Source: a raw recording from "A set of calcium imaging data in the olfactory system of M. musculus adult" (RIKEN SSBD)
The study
In vivo two-photon calcium imaging of the adult mouse olfactory system (sensory neuron cell bodies, their axon terminals in glomeruli, and mitral/tufted cells), comparing activity during nasal airflow and during odors at several dilutions.

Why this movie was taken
It is one trial of a concentration series with octylamine, 'Pna' (probably phenethylamine) and blanks. The odor here is octylamine 1:900 (read from the file label). The mouse is alive and tracheotomized, with artificial sniffing, one cycle per 0.6 s (inferred). GCaMP3 (brighter when calcium rises) reports mitral/tufted cells, inferred to be dendrites in glomeruli. Both panels show the same 509 x 24 µm strip, 0.66 µm per pixel, enlarged 3x. Top: fluorescence in gray. Bottom: dF/F against the mean of 48-53 s, 4 µm blur: black no change, red +30%, yellow +80%, white +150% or more, blue -25%, cyan -50%. 207 frames, 0.106 s apart, each the mean of 3 scans, cover 48.0-69.8 s of a 73 s recording. Stimulus times are not recorded; onset near 55 s is an estimate for the series. No motion or bleaching correction; detector offset not subtracted.

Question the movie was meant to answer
Does fluorescence in the strip change around or after the estimated odor time, and if so where, when and in which direction?

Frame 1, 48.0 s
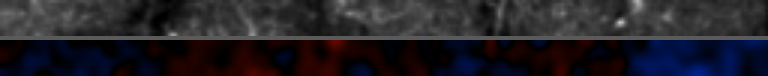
The strip probably crosses several glomeruli of the olfactory bulb, where sensory axons sharing one odorant receptor type release glutamate onto the apical dendrites of mitral and tufted cells. Periglomerular and short-axon cells add inhibition, so a glomerulus's output can rise or fall. GCaMP3 follows calcium entering these dendrites through glutamate receptors and voltage-gated channels, smoothing fast spiking into slower signals. Fine, mottled neuropil with a few brighter processes fits dendritic tufts, and the dark gaps 100 µm or so apart could be glomerular borders or blood vessels.

Tracheotomy separates breathing from nasal airflow, so each artificial sniff delivers air on a fixed rhythm. In other work, airflow alone can activate some sensory neurons mechanically. The trial asks whether octylamine, an amine, adds to or suppresses that activity, and in which glomeruli.

The dendrites are now in their pre-odor state, about 7 s before the estimated onset. Calcium is close to baseline along most of the strip, slightly above its mean in the middle stretches and modestly below it toward one end. Because this moment belongs to the baseline window, these patches probably reflect sniff-linked or spontaneous fluctuation, noise or slight tissue movement. One frame cannot separate them.

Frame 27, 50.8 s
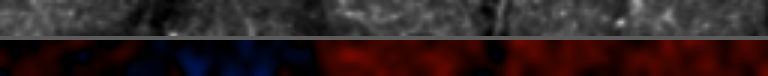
The mitral/tufted dendrites follow the artificial sniff rhythm, and one territory peaks later in the cycle than its neighbours. Calcium beyond the central dark gap rises by roughly 5-10% once per sniff, every 0.6 s, with peaks at 49.0 and 50.8 s among others. The dendrites just before the gap rise by about 4-7% some 0.15 s later, for example at 49.8 and 50.3 s, when those beyond it are already falling. This is a lag of about a quarter cycle, not strict opposition.

The change of timing at this gap supports the idea that it is a glomerular border, with dendrites on each side sharing their own sensory input. In other work, mitral and tufted cells prefer different sniff phases, shaped by airflow-driven input and local inhibition. A brightness change shared by the whole strip would not produce the lag, and the tissue moves sideways with the sniff by only about 0.1 µm, though an axial shift is not measured.

These swings reverse within a second and precede the estimated odor onset, so they set the fluctuation an octylamine response must exceed.

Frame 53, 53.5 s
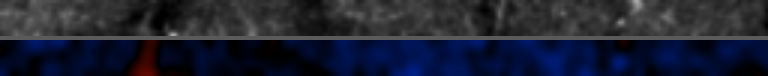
The mitral/tufted dendrites are still cycling with the artificial sniff, and no lasting response has appeared. The phase order repeats: dendrites before the central gap rise modestly at 52.1 s, those beyond it at 52.6 s, and nearly the whole strip is slightly low at 53.5 s. Each state matches one about 1.8 s earlier, or three sniffs (50.3, 50.8 and 51.7 s), which strengthens the case for sniff locking, though sniff-locked focus shift remains possible.

Because the baseline is an average over peaks and troughs, the widespread dip probably marks the part of the cycle when calcium is being cleared between bouts of input. It need not mean active inhibition, and it comes before the estimated odor onset.

The one local rise at 53.5 s follows a thin process in the dark gap nearest one end. That could be calcium in a single dendrite, but against so dim a background a slight tissue shift would look the same.

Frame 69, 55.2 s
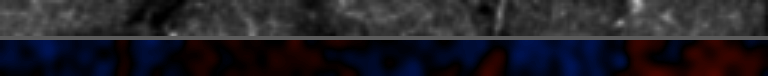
The mitral/tufted dendrites keep cycling with the artificial sniff and show no sustained response by the estimated odor onset. Beyond the central gap, calcium rises at 53.7, 54.3 and 54.9 s and falls back at 54.0, 54.7 and mostly at 55.2 s, close to the 0.6 s airflow cycle. This fits a brief calcium influx with each sniff, followed by clearance.

The widest rise, at 54.3 s, averages only about 5-10% and has reversed by 54.7 s. Dendrites just before the gap peak slightly later, at 53.9, 54.5 and 55.1 s, so the two sides briefly overlap at 53.8 s before they diverge. That is what a fixed lag between two glomeruli predicts.

At 55.2 s the far-end dendrites are about 4% above baseline while their neighbours are low. The size is no larger than earlier sniff-linked swings, but the moment is unusual: their own rhythm should be at its trough. This could be the earliest odor effect, although it would have to outlast a cycle to count as a response.

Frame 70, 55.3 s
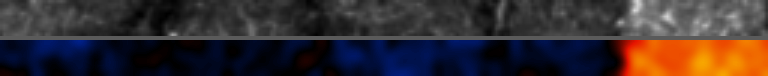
The mitral/tufted dendrites at the far end now fire together in what is probably the first octylamine response. Within about 0.1 s, their GCaMP3 signal jumps from near baseline to roughly 50% above it, several times any earlier sniff-linked swing. The same bright processes stay in place and brighten along with the neuropil between them, so calcium entry fits better than a focus shift.

The rise fills about 95 µm, up to the edge of the field, and stops sharply at its inner border, as expected if one glomerulus receives input from axons sharing an octylamine-sensitive receptor. In other work, glutamate spillover and gap junctions synchronize dendrites within a glomerulus, which could explain such uniform recruitment.

The patchy rise here at 55.2 s may have been the leading edge. The other territories stay near or slightly below baseline, no lower than in earlier sniff troughs, so lateral inhibition is not shown. The timing fits the estimated odor onset, but persistence is still untested.

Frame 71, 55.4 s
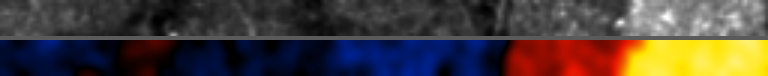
A second glomerulus now joins the probable octylamine response. Its dendrites lie next to the far-end group and go from slightly below baseline to roughly 20% above it in one frame, about 0.1 s after their neighbours. Meanwhile the far-end dendrites climb from about 50% to 90%, so calcium is still entering faster than it is cleared, or GCaMP3 is still catching up.

The new rise fills about 80 µm and stops sharply at the next dark gap. It is nearly even across that width and does not fall off with distance from the brighter glomerulus, so scattered light is unlikely to explain it. Probably a second set of sensory axons drives these dendrites later and more weakly, with a receptor that is less sensitive to this odor or slower to respond; excitation through local circuits is another possibility.

The dendrites beyond the central gap are about 10% low, slightly below their earlier troughs at a moment when their rhythm should be turning upward. That may be the start of suppression, though one frame cannot prove it. The territories farther away are only about 4% low.

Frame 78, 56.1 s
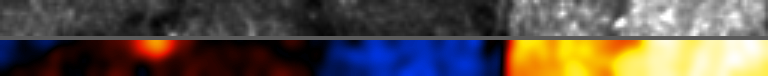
The far-end and second glomeruli now hold their calcium rise through a full sniff, passing the persistence test for a probable octylamine response. The far-end dendrites climb to nearly 140% above baseline by 55.9 s. The second group reaches about 50% at 55.5 s, eases to about 35% at 55.8 s and climbs to about 70% by 56.1 s. This dip and recovery suggests that each odor-laden sniff adds calcium before the last load is cleared.

The dendrites between the central gap and the second glomerulus go the other way, sinking from about 10% to 16% low. Their earlier rhythm predicted rises near 55.5 and 56.1 s, and both are missing, so suppression is now likely. It could come through periglomerular or short-axon inhibition, or from reduced sensory drive.

The territory before the central gap is briefly excited too. At 55.7 s, its usual sniff phase, it rises to about 16%, more than twice its earlier peaks, and returns to near baseline by 56.0 s. Octylamine probably adds weakly to the airflow input here.

A small spot in the dark gap nearest the opposite end builds to about 60%, perhaps a single process.

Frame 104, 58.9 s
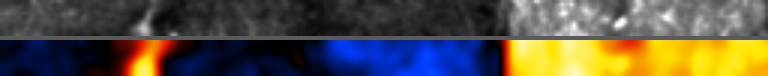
The two responding glomeruli now follow different time courses, so the odor response is not one shared signal. The far-end dendrites take up a large calcium pulse with every sniff, but on a falling base: successive peaks shrink from about 138% at 56.0 s to 109% at 57.8 s and 97% at 58.4 s, and troughs sink from about 90% to 50%. The second glomerulus pulses more weakly on a rising base, its peaks growing from about 70% to 100%. At matching sniff phases (56.1, 57.9 and 58.5 s) the first is weaker and the second stronger, so sniff timing alone cannot explain the reversal. Receptor adaptation or presynaptic inhibition may weaken the first, while input to the second builds.

The territory beyond the central gap has lost its sniff rhythm and lies flat at about 18% low, while dendrites before the gap still cycle. A focus shift would not silence one territory alone, so the sniff-driven input to these dendrites, or their response to it, is probably suppressed. The territory before the gap has ended its brief excitation, a weaker pulse at 56.4 s being the last clear one.

The process in the gap nearest the opposite end grows in two steps: its upper arm is already near 50% at 56.1 s, and its widened part joins from about 57.4 s, reaching about 100% by 58.7 s. The widened part could be a juxtaglomerular cell or dendritic branch point. Neighbouring tissue shifts by less than about 0.5 µm, so drift is an unlikely cause.

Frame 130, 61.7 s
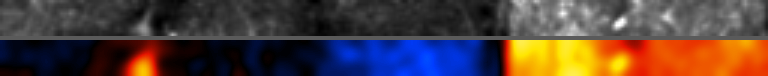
The excitatory responses are now beginning to wane, perhaps because the odor is clearing (its end is not recorded) or receptors are adapting. The far-end glomerulus leads: its dendrites still swing with the sniff, from about 50-60% at 59.3 and 59.9 s to 80% at 60.3 s, but at 61.7 s, a sniff phase matching the first two, they reach only about 40%. The second glomerulus holds near 90-100% until 60.3 s, then eases to about 75-80%.

A bright, compact body at their border stays near 80% as the far-end dendrites fade, so it is probably a separate juxtaglomerular cell or process.

The process near the opposite end stays strong until 60.7 s, then falls to about 55%. Its thin arm fades earlier and further than its widened part. This return without an obvious sideways shift favors calcium clearance over tissue drift, perhaps faster in the thin arm.

The territory beyond the central gap stays 15-20% low, so its probable suppression is outlasting the excitatory peaks.

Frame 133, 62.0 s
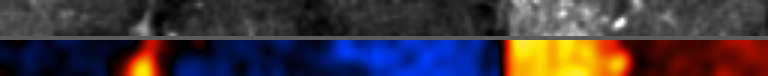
The far-end glomerulus is now losing most of its response: its dendrites fall from about 45% to mostly 5-15% above baseline in 0.3 s. Their last calcium pulse came at 61.4 s; 62.0 s is within 0.1 s of the time the next should peak, yet the signal is below every trough since onset. Excitatory drive has probably stopped within one sniff, perhaps because the odor has ended, letting calcium leave faster than it enters. The processes stay in place while dimming with the surrounding neuropil, which argues against a focus shift.

The second glomerulus still holds near 75%, and the compact border body dims only slightly, supporting its separation from the far-end dendrites. I earlier guessed that the second glomerulus might have the less sensitive receptor, but its longer response fits that poorly; slower receptor or circuit kinetics are likelier.

The process near the opposite end recovers slightly. The territory beyond the central gap stays flat and nearly 20% low, so its probable suppression does not depend on continued far-end activity.

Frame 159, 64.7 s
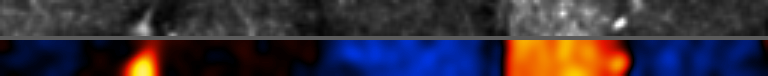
The far-end glomerulus has now ended its probable octylamine response, while the second shuts down slowly through a train of sniff-timed pulses. By 62.3 s the far-end dendrites fall to baseline, then stay about 5-12% low with small sniff-timed ripples. Excitatory drive has probably stopped; the undershoot could reflect inhibition or adapted axons. Bleaching is unlikely, because a blank trial of this strip shows no such loss.

The second glomerulus peaks at about 84% at 62.4 s, 73% at 63.6 s and 56% at 64.7 s, with troughs deepening from about 70% to 30%. Its pulses have also changed timing: they now peak about half a sniff away from the far-end ripples, although before the odor the two glomeruli cycled nearly together. The drive has therefore changed in kind as well as in size. Perhaps each sniff of clean air now briefly inhibits these dendrites, or residual odor reaches them at another point in the cycle. In other work, glutamate input to some glomeruli also stays raised after odor offset (PMC8059884). The border body dims and pulses with this glomerulus, perhaps linking it.

The process near the opposite end regains about 90% in its widened part and stays there, so its calcium signal is prolonged rather than cleared. The territory beyond the central gap stays about 15-20% low even as far-end excitation has ended.

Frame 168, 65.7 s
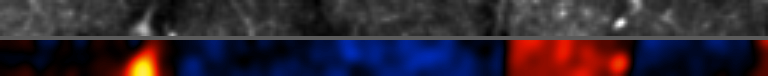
The second glomerulus is still pulsed by each sniff, on top of a fading response. Its dendrites fall from about 55% above baseline at 64.7 s to 30% by 65.0 s, rebound to about 50% at 65.4 s and sink to about 22% at 65.7 s. The rebound comes one sniff after the first high point. Peaks and troughs both fall a little, so the low final value is mostly sniff phase, with modest decay. The border body rises and falls in step, strengthening its link to this glomerulus.

The far-end dendrites cycle in the opposite sense, about 10% low at the second glomerulus's peaks but close to baseline at 65.0 and 65.7 s. They have kept their pre-odor sniff phase; it is the second glomerulus that has shifted by about half a cycle. So its calcium falls when airflow excites its neighbour, as if each sniff interrupted a lingering excitation, although odor arriving later in the cycle would look the same.

The territory beyond the central gap stays about 11-17% low, but small rises return at 65.1 and 65.7 s, one sniff apart and at its pre-odor phase. Its airflow response is probably starting to recover. The widened part of the process near the opposite end remains near 90% without cycling.

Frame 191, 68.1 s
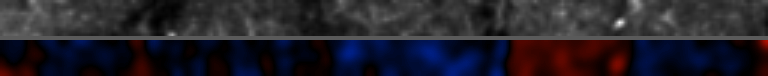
The second glomerulus is now losing its response: each sniff still produces a pulse, but on a falling base. Its dendrites rise to about 45% above baseline at 66.0 s and 40% at 66.5 s, then reach only about 35% at 67.2 s. At 68.1 s, four sniffs after 65.7 s and so at a matching phase, they fall to about 8%, from about 22%. The lingering drive is therefore fading; the border body declines with it.

The process near the opposite end loses calcium steadily, its widened part falling from about 90% to below 10% by 67.9 s, without following the sniffs. Its thin arm fades before the widened part, and a small bright spot beside it stays put. This favors slow clearance after prolonged activity over drift.

The territory beyond the central gap is recovering its sniff rhythm. Its troughs stay about 14-16% low, but its peaks climb from about 10% low at 65.8 s to 6% low at 68.1 s, at the same sniff phase as before the odor. A smooth brightness loss cannot do this, so bleaching alone is ruled out and probable suppression is easing.

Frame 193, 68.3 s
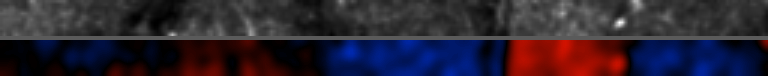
The second glomerulus still pulses with each sniff, although its response has nearly decayed. Its dendrites stay near 8% above baseline at 68.2 s, then rise together to about 20% at 68.3 s, with the border body following. This rise starts within 0.1 s, as at response onset, so calcium entry remains brisk but each sniff now yields less of it. At nearly the same sniff phase at 65.4 s, these dendrites were near 50%.

The territory beyond the central gap and the far-end dendrites sink to about 10% low. Both are already turning down at 68.2 s, before the second glomerulus rises, so that rise is unlikely to trigger the dip through lateral inhibition. Their own sniff-timed loss of input is likelier. Beyond the gap this is a normal down-stroke of a rhythm that was absent during the strong response, so it does not undo the recovery seen at 68.1 s.

Dendrites before the central gap rise about 5%, restoring the pre-odor lag across it. The process near the opposite end is now almost at baseline.

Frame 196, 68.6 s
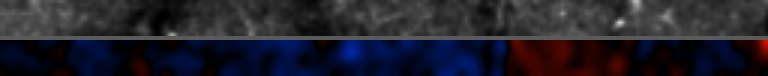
The second glomerulus completes a brief sniff-timed calcium pulse, its response now small. Its dendrites hold about 20% above baseline until 68.4 s, then fall through about 12% to roughly 6% at 68.6 s. The border body dims with them. This low point comes within about 0.1 s of the sniff phase that gave about 8% at 68.1 s, so the base has dropped only slightly further. Falling by more than half in about 0.2 s is quick for GCaMP3, judging by other work, so inhibition timed to the sniff may cut the pulse short; a sniff-locked axial shift is not excluded.

The far-end dendrites move oppositely, from about 8% low to near baseline, so a shared brightness loss cannot explain the fall. Dendrites before the central gap lose their small rise by 68.5 s. The territory beyond it is lowest at 68.4 s, about 14% low, and eases to about 6% low, as expected if its airflow response is returning on a still lowered signal.

A small patch at the extreme edge of the field is about 25% above baseline. It was already slightly raised after the far-end response ended and ripples with the far-end dendrites, so it is probably a lingering part of that excitation or a neighbouring structure, too cut off to identify.

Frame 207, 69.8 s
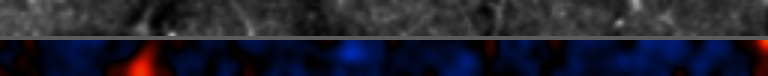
The second glomerulus has now essentially finished its probable octylamine response. Its sniff-timed calcium peaks shrink from about 11% at 69.0 s to about 3% at 69.6 s, and its dendrites dip slightly below baseline at 69.4 and 69.8 s. The border body dims with them.

The territory beyond the central gap regains most of its sniff-timed rise, climbing from about 12% low at 69.1 s to baseline at 69.4 s. At a similar phase at 68.1 s it was still about 6% low, so its probable suppression is easing as odor-driven activity ends. It falls again by 69.6 s, so recovery is incomplete. Dendrites before the gap rise at 68.8 and 69.5 s, after those beyond it, as before the odor.

The process near the opposite end brightens again, mainly in its widened part, to about 30-40%. Repeated activation fits better than drift, because the surrounding tissue shifts by less than about 0.6 µm. The earlier rise, partial dip, second plateau and fall of this process recur with octylamine 1:100 and with the other odor, but not in a blank trial, so its main response is probably odor-driven even though this last rise is unexplained.

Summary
Sensory axons drive mitral/tufted dendrites within glomeruli, while local interneurons shape the output; GCaMP3 reports the resulting calcium. From 48 to 55.2 s, calcium rose by about 5-10% with every 0.6 s artificial sniff, dendrites just before the central gap lagging those beyond it by about 0.15 s. At 55.3 s the far-end dendrites rose abruptly to about 50%, and the neighbouring glomerulus followed at 55.4 s. The far end peaked near 140% at 56.0 s, weakened sniff by sniff, gave its last pulse at 61.4 s and reached baseline by 62.3 s. The second glomerulus built to about 105% by 59.6 s, then decayed to baseline by 69.4 s; after about 62 s its sniff pulses peaked half a cycle away from those of the far end. The territory beyond the central gap lost its sniff rhythm from 55.5 s, lay flat at 18-19% low until about 62 s, and regained rhythm and signal up to 69.8 s. The territory before the gap was briefly excited to about 16% at 55.7 s. A process near the opposite end responded from about 55.5 to 67.5 s, with a partial dip near 62 s.

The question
Yes: fluorescence changes at the estimated odor time, in both directions. Increases: the far-end glomerulus from 55.3 s until about 62 s, its neighbour from 55.4 s until about 69 s, the process near the opposite end, and a brief rise before the central gap (frames at 55.3, 61.7 and 65.7 s). Decrease: beyond the central gap, where the sniff-timed calcium rises vanish as well as the mean signal. Bleaching or drift is not a sufficient cause, because the rhythm returns and the tissue moves by less than about 0.6 µm sideways. In the blank trial the two glomeruli gain at most about 25%, the process does not respond, and the territory beyond the gap dips about 9% but keeps its rhythm; so something linked to odor switching has a small effect of its own. Octylamine 1:100 gives the same pattern at least as strongly. Attribution to octylamine is therefore well supported, although stimulus times are unrecorded.

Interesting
1. Adjacent glomeruli start within about 0.1 s of each other but end some 6-7 s apart, also at 1:100. Different receptor kinetics, adaptation or local inhibition could explain this; in other work, glutamate input itself can outlast the odor in some glomeruli (PMC8059884). I am confident of the difference, not its cause. Imaging the sensory axon terminals with timed odor valves would separate input from circuit effects.

2. The territory beyond the central gap is suppressed: its airflow rhythm falls from about 6% to almost nothing while dendrites before the gap keep cycling. The other odor at 1:900 and 1:8100 lowers it similarly while exciting the two glomeruli only weakly, so strong activity in them is not required. Lateral inhibition from elsewhere is possible, but in other work such suppression usually comes with reduced glutamate input (PMC8059884). I am confident of suppression, not of its source. Glutamate imaging in the same glomerulus, or local GABA receptor block, would decide.

3. The second glomerulus shifts its sniff pulses by about half a cycle when the far-end response ends, at 1:100 as well. Before the odor it cycled nearly with its neighbours; afterwards its calcium falls when theirs rises. Each clean sniff may interrupt a lingering excitation, or residual odor may arrive later in the cycle. I am confident of the shift, not its cause. Pausing airflow just after the odor would test it: an interrupted excitation should then stay smooth and high.

